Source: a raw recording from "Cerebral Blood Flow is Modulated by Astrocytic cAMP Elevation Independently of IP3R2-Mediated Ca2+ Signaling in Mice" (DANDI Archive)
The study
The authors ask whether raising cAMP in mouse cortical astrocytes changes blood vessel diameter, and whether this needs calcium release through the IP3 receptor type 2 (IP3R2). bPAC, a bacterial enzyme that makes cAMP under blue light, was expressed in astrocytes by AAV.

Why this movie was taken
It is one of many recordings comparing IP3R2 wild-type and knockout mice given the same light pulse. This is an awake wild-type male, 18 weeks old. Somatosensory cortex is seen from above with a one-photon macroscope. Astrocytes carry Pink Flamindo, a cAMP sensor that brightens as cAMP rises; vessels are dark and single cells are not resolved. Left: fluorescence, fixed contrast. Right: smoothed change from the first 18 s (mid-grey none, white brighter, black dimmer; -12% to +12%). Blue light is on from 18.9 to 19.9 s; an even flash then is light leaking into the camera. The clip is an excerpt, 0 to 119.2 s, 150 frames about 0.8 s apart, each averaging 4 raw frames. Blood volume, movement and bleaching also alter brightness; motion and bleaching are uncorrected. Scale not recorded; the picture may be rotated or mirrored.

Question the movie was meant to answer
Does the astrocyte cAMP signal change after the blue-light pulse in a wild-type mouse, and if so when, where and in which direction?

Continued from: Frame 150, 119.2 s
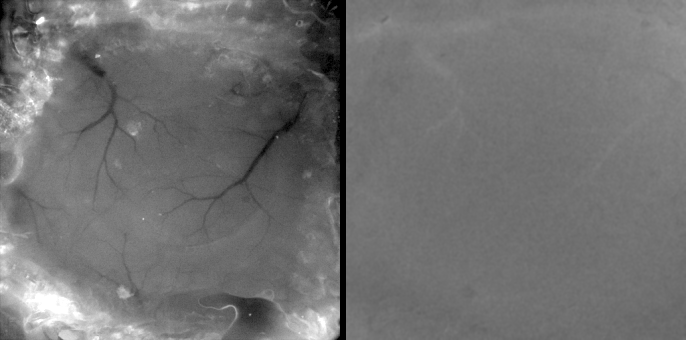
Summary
Astrocytes normally make cAMP through Gs-coupled receptors and clear it with phosphodiesterases. Here bPAC bypasses the receptors, and Pink Flamindo reports the product. Before the light, pooled astrocyte signal stayed near baseline, apart from a diffuse lift of about 1% around 11 to 14.4 s, when the field shifted slightly and the surface vessels swung from bright to dark. The pulse produced a field-wide flash at 19.2 s, mostly leaked light. By 20.8 s the central cortex remained 6 to 7% above baseline; it climbed in darkness to 7 to 8.5% by 23.2 s and about 9% at 28 to 29 s, so bPAC was probably still outpacing breakdown. The rise was broad, without a spreading wave. It eased to about 7% at 44.8 s, 4% at 56.8 s and 1% at 73.6 s, and the last local trace faded at about 110 s. Clearance probably drove much of this, with bleaching or blood volume contributing. Surface vessels fluctuated briefly throughout, mostly with signs of movement; the upper-left branches widened by 3 to 4% for about 20 s after one movement, not after the pulse.

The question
Partly: the astrocyte Pink Flamindo signal rises after the pulse, broadly over the exposed cortex, strongest in the lower centre and weakest at the margin. The frame at 19.2 s cannot be used and 20.0 s is ambiguous. The frames from 20.8 to 28.8 s show the key evidence, growth in darkness, and those to 37.6 s show persistence. The signal halves by about 56 s, and the local excess becomes a trace by 104.8 s. Timing and direction are clear, but attribution to cAMP is only probable, because there is no bPAC-free control and true onset is hidden by the flash. Blue light alone changed Pink Flamindo little in cultured cells (PMC5544736), which makes photoswitching less likely. The late level below baseline does not show that cAMP fell below rest. A second recording from this mouse rose and fell alike, to about 6.5%, and one knockout recording rose to about 8%, so the cAMP rise itself does not obviously need IP3R2; these few recordings cannot test vessel effects.

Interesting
1. Astrocytes kept building the signal for about 9 s after a 1 s pulse, then took over a minute to lose it, slower than the 10 s half-decay of bPAC-driven currents in neurons (PMC8522238). Slow bPAC shut-off, slow phosphodiesterase clearance or sensor unbinding could set this pace. I am fairly sure of the persistence, unsure of the cause. Phosphodiesterase inhibitors, graded pulses and bPAC-free controls would test it.

2. The lower centre kept an advantage of about 1% over its surroundings until nearly 60 s, while the overall signal halved, and stayed visible to about 110 s. Astrocytes there may make more cAMP or clear it more slowly, but uneven light, expression or bleaching is equally plausible. Confidence is high for the patch, low for the cause. Mapping the light and expression, then imaging single cells, would help.

3. Both large vessel trees brightened together before and after the light, usually as the field shifted slightly, then often darkened within 2.5 to 4 s. After the shift at about 61 s only the upper-left branches widened, and they did so after a movement in the second recording too. Running-linked venous emptying and arterial dilation (PMC11931294, PMC7556878) could explain this, though movement alone may explain the brightening. I am sure of the swings and their link to movement, less so of the sub-pixel widening. Motion correction, running and pupil records, and two-photon diameters would separate these.

